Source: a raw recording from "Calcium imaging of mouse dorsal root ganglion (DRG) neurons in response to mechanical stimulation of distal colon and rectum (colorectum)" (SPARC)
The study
The authors removed mouse colorectum with its spinal nerves and T12 to S1 DRGs, kept them in 32–34°C Krebs solution, and imaged whole ganglia while stimulating the colorectum by distension, mucosal shear and then chemicals, to characterise colorectal afferents and map them among the ganglia.

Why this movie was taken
It is one of many recordings, covering different ganglia, mice and stimuli. It shows the L2 DRG of a 20.1-week female, zymosan group (treatment not explained in the record). VGLUT2 sensory neurons express GCaMP6f (brighter when calcium rises); widefield. The stimulus, inferred from the file name, is probably graded distension (15 to 60 mmHg); onset times are not recorded. Top: fluorescence, reduced in size. Bottom: same field, aligned, showing each spot's rise over its baseline relative to its surroundings (black none, white 4%), lightly smoothed; it hides field-wide changes, and movement, focus shifts, debris or dust can light it up. 175 frames, one in 12 of 2100, over about 35 s (timing taken from this mouse's other recordings), so brief events can be missed. Scale unknown. Only a small share of a ganglion's neurons serve the colon, and the recording may be uneventful.

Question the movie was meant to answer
Do any neurons in this ganglion change their calcium signal during the colorectal stimulus, and if so which, when and how?

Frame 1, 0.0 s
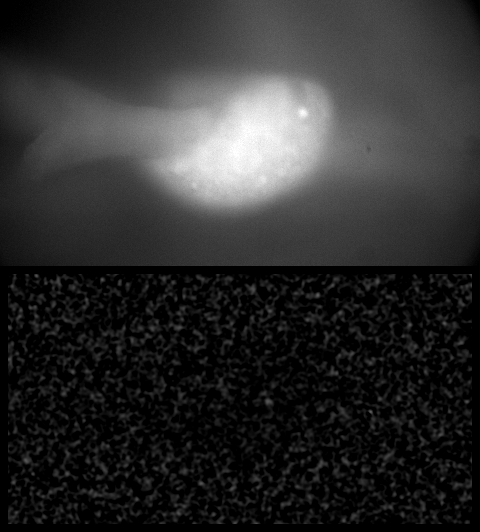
This L2 dorsal root ganglion holds the cell bodies of sensory neurons whose axons split, one branch running to peripheral tissue and the other to the spinal cord. A small minority innervate the colorectum, where stretching the wall should open mechanically gated channels in their endings. Spikes then travel along the nerve and can invade the soma, where voltage-gated calcium channels let calcium in and GCaMP6f brightens. From other work, this indicator rises within tens to hundreds of milliseconds and decays over roughly a second or less after brief firing, so an afferent firing steadily through a distension step should stay bright. The probable graded distension would test whether any L2 neurons respond, and at what threshold.

At the start, the ganglion appears largely quiet. Its packed VGLUT2 neurons give a bright, blurred glow, with a dimmer, forked nerve or root trunk leaving one end. One soma near the opposite end stands out, with a few fainter ones along the margin, but resting brightness may reflect high indicator expression, shallow depth or raised calcium, including in an unhealthy cell. The bright soma shows no clear rise over baseline. One faint spot in mid-ganglion barely exceeds the noise, so it could be weak activity or chance.

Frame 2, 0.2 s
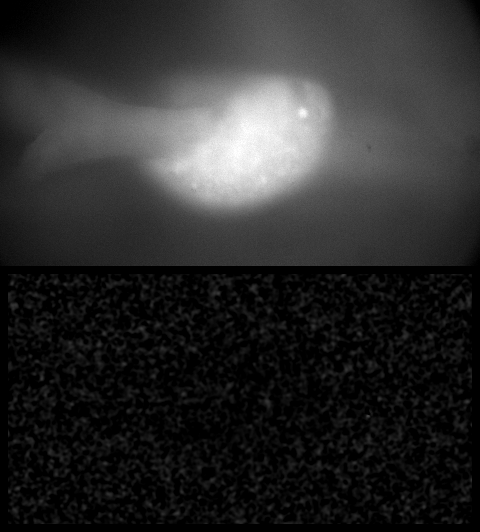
The ganglion stays quiet: no soma shows a calcium rise that stands clear of the background flicker, and the bright soma near the far end keeps its glow with no gain over baseline. Its brightness therefore still says nothing about firing.

The faint mid-ganglion spot has dimmed almost to noise level. A neuron that had fired briefly could lose GCaMP6f signal this way as calcium is pumped out or buffered, but so small a change over two samples fits chance equally well, and nothing suggests sustained firing. The one tiny new speck lies beyond the ganglion's edge, on a dark particle, so it is probably slight movement of debris and not a neuron.

Either the stimulus has not begun, or no L2 afferent has yet responded detectably. A fifth of a second is too short to choose between them, so this serves mainly as a near-resting reference.

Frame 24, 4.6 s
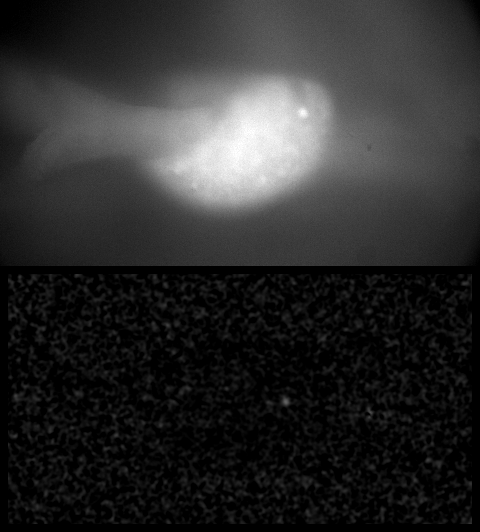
One neuron has probably begun to fire. A compact, soma-like spot in the half of the ganglion nearer the bright soma now stands above the noise at about 2%. Its GCaMP6f signal begins to lift faintly from about 3.4 s and climbs for over a second, slower than the response to a single spike, which fits spikes repeatedly invading the soma and opening voltage-gated calcium channels. Glow from neighbouring and deeper neurons would dilute a larger change in one cell. The spot lies about two soma widths from the faint mid-ganglion one noted earlier, so it is not the same source.

Tissue movement is a weaker explanation, because the ganglion holds still through the rise and the sharp-edged bright soma, which should reveal a shift best, shows no gain. The speck and diffuse patch outside the ganglion, strongest near 1.6 s, lie on and beside the debris, and probably reflect slight motion or focus drift there.

Whether this is a colorectal afferent responding to distension or spontaneous firing depends on whether the signal persists or recurs.

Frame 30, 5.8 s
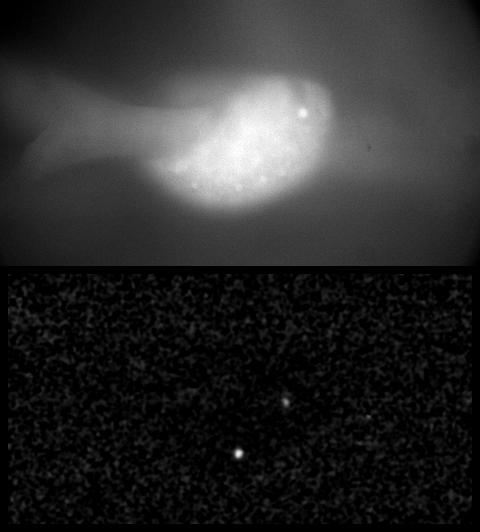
A second neuron, near the ganglion's margin among the faint somata there, has begun firing strongly. It emerges from the noise at 5.4 s and reaches about 5 to 6% over its surroundings by 5.8 s. It now shows as a distinct soma in the fluorescence, where none stood out at 4.6 s, and neighbouring somata stay unchanged, which argues against movement or refocusing. A single spike's GCaMP6f signal usually peaks faster than this 0.4 s climb, so calcium from a train of spikes is probably accumulating.

The first neuron has stayed raised throughout, at about 2%, which strengthens the case for real activity and suggests continued firing, or slow calcium clearance, rather than one brief burst.

Two onsets within about 2 s in a quiet ganglion could be colorectal afferents of different thresholds recruited as pressure rises. The ganglion has not yet moved at all, however, so nothing in the tissue shows that distension has started, and independent spontaneous firing is at least as likely.

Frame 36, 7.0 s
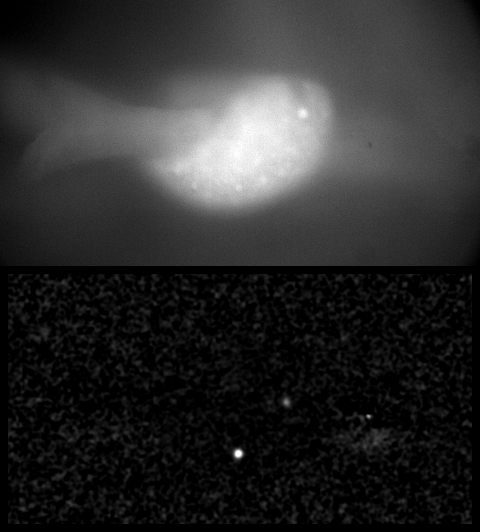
The marginal neuron holds its calcium high, at about 6%, probably because spikes keep reaching the soma and calcium entry at least matches removal. Its display signal stays at the 4% ceiling from 6.0 s through 7.0 s. The first neuron has been raised for more than 3 s, but not evenly: it sags from over 2% to about 1.3% around 6.6 s and is back above 2% at 7.0 s. Its firing probably slackened and then picked up, which is neither simple adaptation nor a steady discharge.

Persistence of this kind could come from slowly adapting stretch-sensitive afferents, from spontaneous bursts, or from slow calcium clearance prolonging either signal. No third neuron joins, so the activity remains confined to two cells.

The patch outside the ganglion returns and grows from about 6.4 s as the debris shifts beside it, and at 7.0 s the ganglion itself makes its first clear shift, a small fraction of a soma's width. Motion transmitted from the gut could cause this. Both somata were active before it and hold their places, so it did not create their signals.

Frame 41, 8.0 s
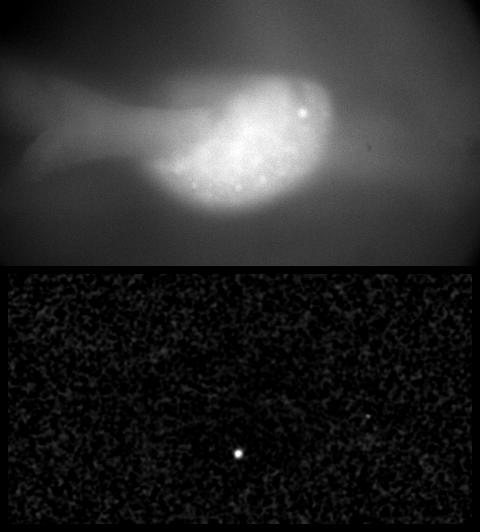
The first neuron has probably stopped firing, or slowed so far that calcium removal outpaces entry. Its signal weakens after 7.2 s, is half gone by 7.6 s and is close to the noise by 8.0 s. That fall, with a time constant of roughly 0.7 s, fits GCaMP6f decay as pumps and buffers clear the soma. From its first faint lift, its active period lasted about 4 s.

The marginal neuron remains at the 4% ceiling, with its true rise still between 5 and 6%, slightly below its peak near 7 s, so its firing may have begun to slacken. If both cells are colorectal afferents, the first may adapt faster or need a changing stretch.

The whole ganglion jolts by a small fraction of a soma's width between 7.0 and 8.0 s, back and then forward, and the patch outside it fades over the same second. A distension starting, or a gut contraction, could do this. Motion could distort a weak signal, but the first neuron's signal does not recover when the ganglion returns, so its fall is probably real. That it goes quiet as the tissue starts to move does not suggest that movement was driving it.

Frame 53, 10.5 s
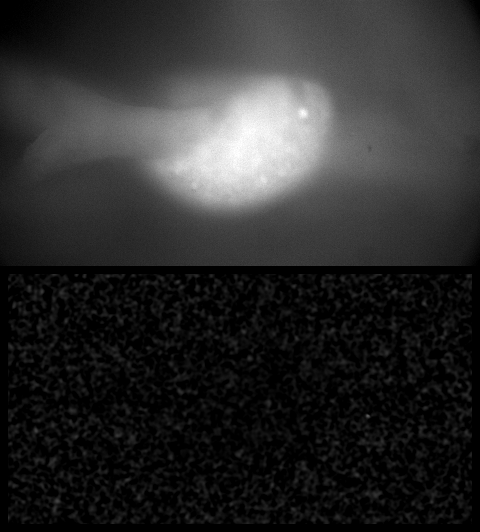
The marginal neuron has now also stopped firing, or nearly so, and is clearing its calcium. Its signal drops below the 4% ceiling soon after 8.4 s, is about half its peak by 9.1 to 9.3 s, is weak at 10.1 s and is barely above the noise at 10.5 s, when its soma has also merged back into the ganglion's glow. A steady decline with no rebounds, with a time constant near 1 s, fits pumps and buffers removing a large calcium load after a spike train. It is slower than the first neuron's decay, which could reflect that load, slow clearance from a large soma, or a firing rate that tapers off.

After the jolt, the ganglion settles by about 8.2 s into a slightly displaced position and holds it through 10.5 s. If a held distension is what keeps it there, both neurons fell silent while the gut was being stretched, which would argue against their being slowly adapting stretch afferents and against a release of pressure having ended their firing. Adaptation, or the end of spontaneous bursts, remains possible. No other soma responds.

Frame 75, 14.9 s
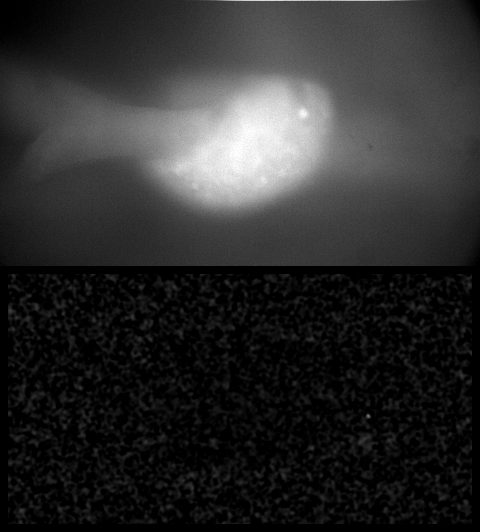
The ganglion has returned to rest, although it is probably being pulled by the gut. The marginal neuron clears its last trace of calcium by about 12 s, and neither it nor the first neuron, nor any other soma, fires again. Each has given one bout so far, with no afterdischarge.

Meanwhile the ganglion slips back from its displaced position at about 11.5 s, then at 13.3 to 13.9 s shifts further than before, by still less than a tenth of a soma's width, and holds there at 14.9 s. Square shifts like these, which come at nearly the same times in another distension recording of this ganglion but not in a shear recording, fit steps of distension. In closely similar preparations pressure is stepped from 15 to 60 mmHg, 5 s per step (PMC6513768). On that reading both neurons began firing before the first step, and the second step has not driven them. That makes spontaneous firing more likely than a distension response, although low-rate firing could be lost in the surrounding glow.

The debris and the patch beside it still come and go, clear at 11.9 and 13.5 s but gone at 12.7 s, without lighting either soma.

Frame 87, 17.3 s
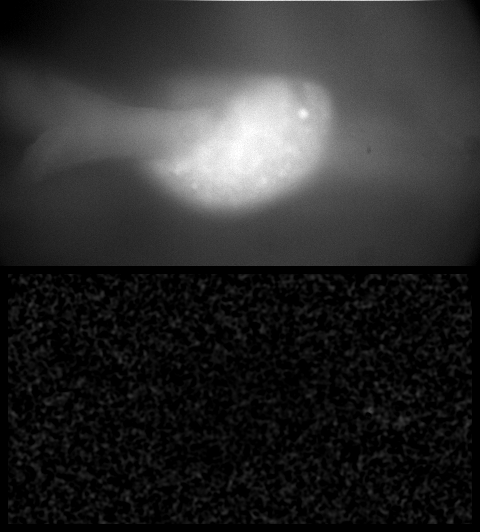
The ganglion stays at rest: no soma, including the two that fired earlier, rises above the noise, so the silence since the marginal neuron cleared its calcium now lasts nearly 7 s. Neither neuron is therefore bursting in a rapid, regular rhythm, but irregular spontaneous bursts could be this far apart.

The ganglion has stayed in its second, larger displaced position throughout, as it would if the gut were being held distended. If that reading is right, an apparently stronger step is driving neither cell to detectable firing. A stretch afferent with a threshold low enough to have fired before the first step would be expected to fire again here, so the silence weakens the case that the earlier bouts were responses to distension.

The debris outside the ganglion has shifted slightly by 17.3 s, and the faint patch now lies on its other side. The bright soma and the marginal somata keep their contrast, so focus has not changed enough to hide a response as strong as the marginal neuron's.

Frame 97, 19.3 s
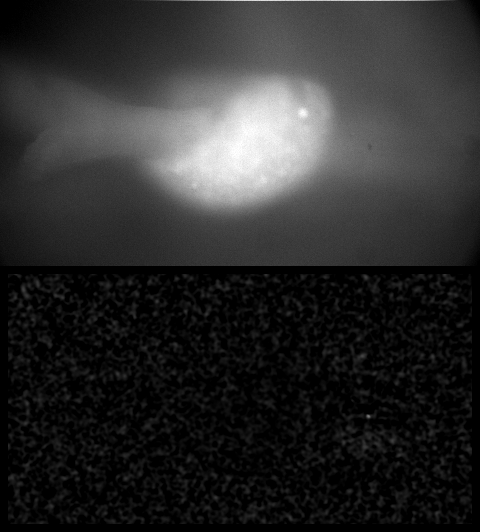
The ganglion remains at rest: neither neuron that fired earlier, nor any other soma, rises above the noise at any sampled moment here, so the silence now approaches 9 s. Each active cell has therefore still given only one bout.

The ganglion springs most of the way back at about 17.9 to 18.3 s, roughly 4.6 s after it was displaced, as would follow if a distension step had just been released. No soma fires at the release, so there is no off-response among the cells in view. Without a pressure trace this timing is inferred from tissue movement, and sparse spontaneous bursting can be neither confirmed nor ruled out.

The only local signals lie beyond the ganglion's edge, on the debris and in the diffuse patch beside it, which moves around the particle and is clear again by 19.3 s. The bright soma shows no gain, so these are motion and not neuronal activity.

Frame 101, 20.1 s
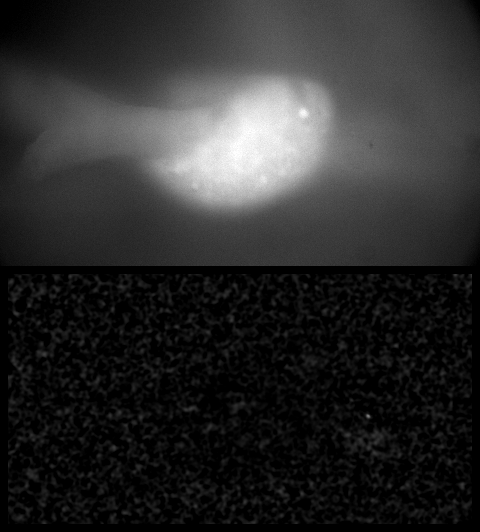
The ganglion stays at rest: no soma, including the two that fired earlier, shows a convincing calcium rise, and the silence now lasts nearly 10 s. Each active cell has still given a single bout.

A faint, elongated streak appears over the ganglion toward the nerve end at 19.9 and 20.1 s, with an even weaker patch in mid-ganglion at 20.1 s. Neither is likely to be a neuron. Marks in nearly the same two places of the field appear when another mouse's L5 ganglion shifts, so they are probably dust in the optics, revealed as the tissue slides beneath it. Their biological meaning is indirect: the ganglion began to shift again at about 19.5 s, the third such shift, as it might if a third step of distension were pulling on its nerve. No neuron has answered its onset.

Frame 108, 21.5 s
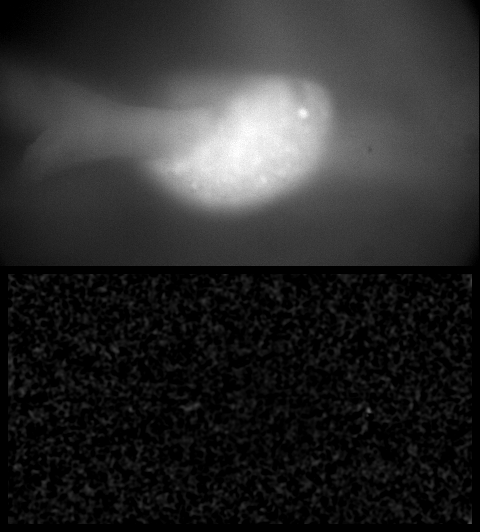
The ganglion stays at rest: neither neuron that fired earlier shows a calcium rise, so their silence now lasts about 11 s, and no other soma has joined.

The faint streak near the nerve end recurs through the interval and is slightly clearer at 21.1 to 21.5 s, at perhaps 1%, while the weaker mid-ganglion patch is lost. It keeps its narrow, arced shape and never rounds into a soma, as expected of fixed dust over displaced tissue and not of a deep neuron filling with calcium. Its persistence suggests that the ganglion is being held off its resting position, so the stimulus, if that is what moves it, is probably still on. If so, a third bout of stretch has recruited none of the cells in view.

The patch outside the ganglion strengthens to 20.9 s, then disappears by 21.3 s as the debris shifts. The streak outlasts it, so loose material outside moves separately from the ganglion.

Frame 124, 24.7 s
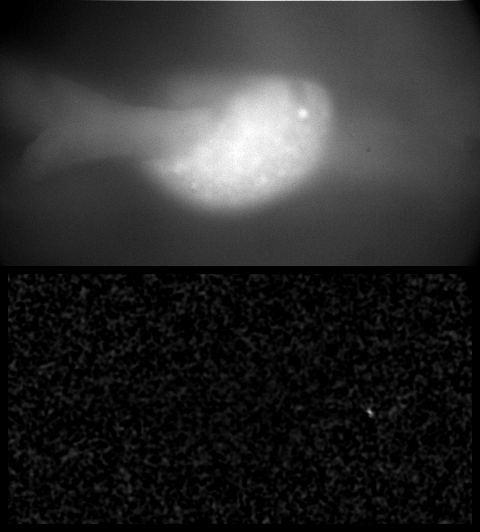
The ganglion has stayed at rest, with neither neuron that fired earlier showing any renewed calcium rise after about 14 s of silence. No other soma has been convincingly recruited. Each active cell has therefore given only one bout in nearly 25 s.

The streak near the nerve end weakens after 22.5 s, returns briefly as a small patch at 24.1 s, and is gone by 24.7 s, so this shift of the ganglion has lasted about 5 s, like the two before it. Three shifts of about 5 s, with pauses between them, look like a programmed series of distension steps. Neither active neuron has followed the later two, whereas an afferent recruited at low pressure should respond again at higher pressures. That is hard to square with a graded distension response and leaves spontaneous activity, or another stimulus, as the likelier source of the early bouts.

The strongest signal lies on the debris outside the ganglion, with a faint patch beside it at 23.7 and 24.1 s, and does not involve either soma.

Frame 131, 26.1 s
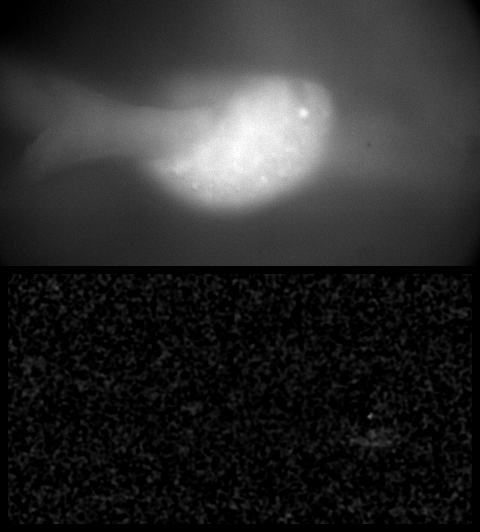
The ganglion stays at rest: no soma, including the two that fired earlier, shows a sustained calcium rise, and their silence now lasts between 15 and 16 s. One bout each remains compatible with sparse spontaneous activity, and less easily with a response to a stimulus that has been repeated since.

Two faint signals are too weak to count as new responders. A small spot near the marginal somata at the nerve end appears at 25.7 and 25.9 s but is lost by 26.1 s, so brief, weak firing there cannot be excluded. At 26.1 s a dim patch shows near where the ganglion meets the trunk, where the earlier streak lay. It is probably the same dust mark, showing that the ganglion is starting to shift again after a pause of roughly 1.5 s. The diffuse patch outside the ganglion reappears on another side of the debris at the same moment, which also points to movement.

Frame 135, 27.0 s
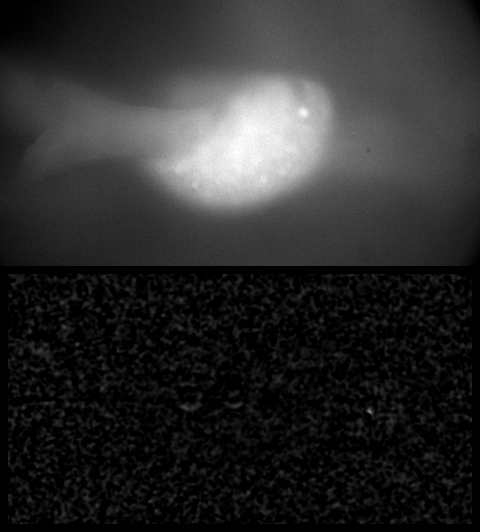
The ganglion stays at rest: neither of the two neurons that fired earlier shows a calcium rise, so their silence now lasts more than 16 s, and no other soma rises convincingly.

The clearest change inside the ganglion is not neuronal. The patch near the trunk sharpens into a short streak at 26.4 to 26.6 s, then by 26.8 s becomes a thin crescent, with a matching one in mid-ganglion. A soma filling with calcium should brighten as a rounded spot, whereas paired crescents curving the same way fit a common shift of the tissue beneath fixed dust in the optics. The patch outside the ganglion fades over the same interval as the debris signal changes shape, which also points to motion.

The crescents are sharper than in the previous shift, so the ganglion has probably been displaced a fourth time, perhaps by a stronger step of distension. Its onset leaves both early neurons silent. The evidence for firing still rests on the two earlier bouts.

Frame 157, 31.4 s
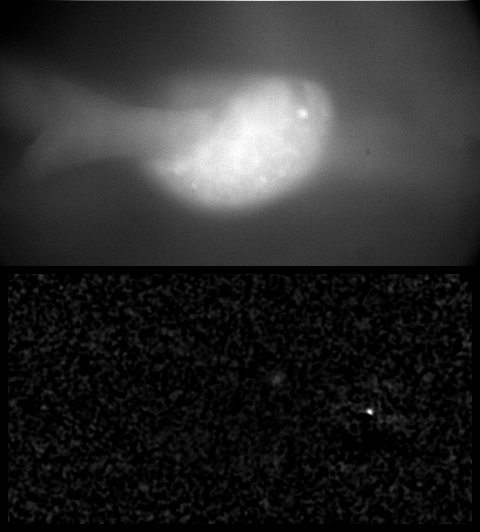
A different neuron may be weakly active in the neuron-rich half of the ganglion nearer the bright soma. By 31.4 s a small, rounded spot of a little under 1% stands there, after fainter traces at 26.8 to 28 s and from about 29.8 s. It lies two to three soma widths from the first neuron that fired, which itself stays at baseline, so this is not a second bout of that cell. The marginal neuron also stays silent, now for about 21 s.

Its rounded shape fits a soma blurred by overlying tissue, and a rise that begins during the fourth and probably strongest displacement would suit a high-threshold afferent. But the ganglion springs to a new position at about 31.0 s, just as the spot becomes clear, so movement or tilt remains a serious alternative until the spot persists or grows.

The crescent near the trunk persists to 30.6 s and vanishes by 31.4 s, so the fourth displacement also lasted about 5 s. A similar one forms beside the debris, where there are no ganglion neurons, as expected of dust.

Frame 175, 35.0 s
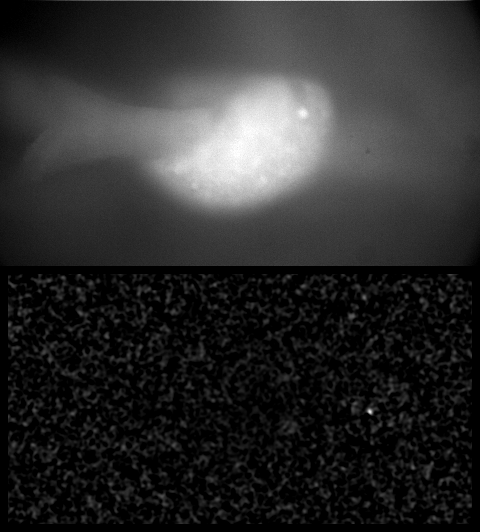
Two further neurons may be weakly active as the recording ends, but the evidence is thin. The spot that appeared by 31.4 s stays in one place, dips at 32.0 s, is clearest at about 32.6 s at 0.8 to 0.9%, and then fades, nearly lost by 35.0 s. As it fades, a second diffuse spot of about 0.8% emerges from 33.2 s toward the margin and is clearest at 34.4 s.

Neither is one of the cells that fired earlier. The first spot lies two to three soma widths from the first neuron, and the second lies many soma widths from the marginal neuron. Both of those stay at baseline, so this is not a repeat of the early sequence.

Both spots are rounded, and an earlier shift of the ganglion at least as large lit neither, so weak firing in deep cells is plausible. They peak after the last displacement has ended, however, so if these are neurons they do not simply follow stretch, and tilt or focus remains an alternative.

The best-supported answer remains two neurons, each with one clear bout between about 3.5 and 11 s, before or around the first shift of the ganglion. Neither can be confirmed as a colorectal afferent.

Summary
DRG neurons carry signals from peripheral tissue to the spinal cord. Stretch of a colorectal ending can trigger spikes that reach the soma, open calcium channels and brighten GCaMP6f. This L2 ganglion began quiet. One neuron in the half nearer the bright soma rose from about 3.4 s, reached about 2% by 4.8 s, dipped and recovered around 6.6 s, and faded by about 8 s. A second, at the margin, rose from 5.4 s to about 6% (above the 4% display ceiling), stayed high until about 8.4 s, then cleared with a time constant near 1 s. Such signals fit spike trains followed by calcium clearance.

The ganglion itself moved in four bouts of about 5 s (roughly 7 to 11.5, 13.3 to 18, 19.5 to 24.5 and 26.3 to 31 s). From 10.5 s to about 30 s, no soma rose convincingly. After that, two weak rounded spots of under 1% appeared in turn. Neither lies on a neuron that fired earlier.

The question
The movie answers this partly. Two neurons changed their calcium signal: one weakly (about 3.4 to 8 s) and the marginal one strongly (about 5.4 to 11 s). The 7.0 s frame shows both; the frames at 0.0, 17.3 and 24.7 s show neither active. The marginal response is clear, the first is well supported, and the late spots are uncertain.

Distension probably did not drive the two clear bouts. The ganglion's four shifts recur at nearly the same times in another distension recording of this ganglion, but not in its shear recording with the same file label, and fit the four 5 s pressure steps used in a closely similar preparation (PMC6513768). Both neurons began firing before the first shift, and neither fired during the later three. Spontaneous firing is the likelier reading. It remains an inference, because no pressure was recorded and pressure could change before the ganglion moves. Deep or low-rate responders may be missed.

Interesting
1. The strongest responder is lost in the ganglion's glow at rest, whereas the brightest soma never rises. Resting brightness is therefore a poor guide to responsiveness here (confident). The bright cell could express more indicator, lie shallower or be unhealthy. Electrical stimulation of its nerve, with a viability dye, would help separate these.

2. A soma at the first neuron's position is also active early in the other distension recording, again starting before the ganglion shifts, while the marginal neuron is silent there. The first cell may be intermittently active on its own (moderate confidence). Spontaneous firing occurs in DRG neurons in inflammatory pain models (PMC11017743). Longer recordings without stimulation, with and without lidocaine on the nerve, would test this.

3. The ganglion's movement may serve as a stand-in for the missing stimulus record (moderate confidence). The first late spot first lifts during the fourth shift, but both outlast it, and a faint spot sits in the first one's place in the shear recording too, so a weakly active deep cell is possible (low confidence). Synchronised pressure, full-rate imaging and several focal depths would show whether such cells are high-threshold afferents.

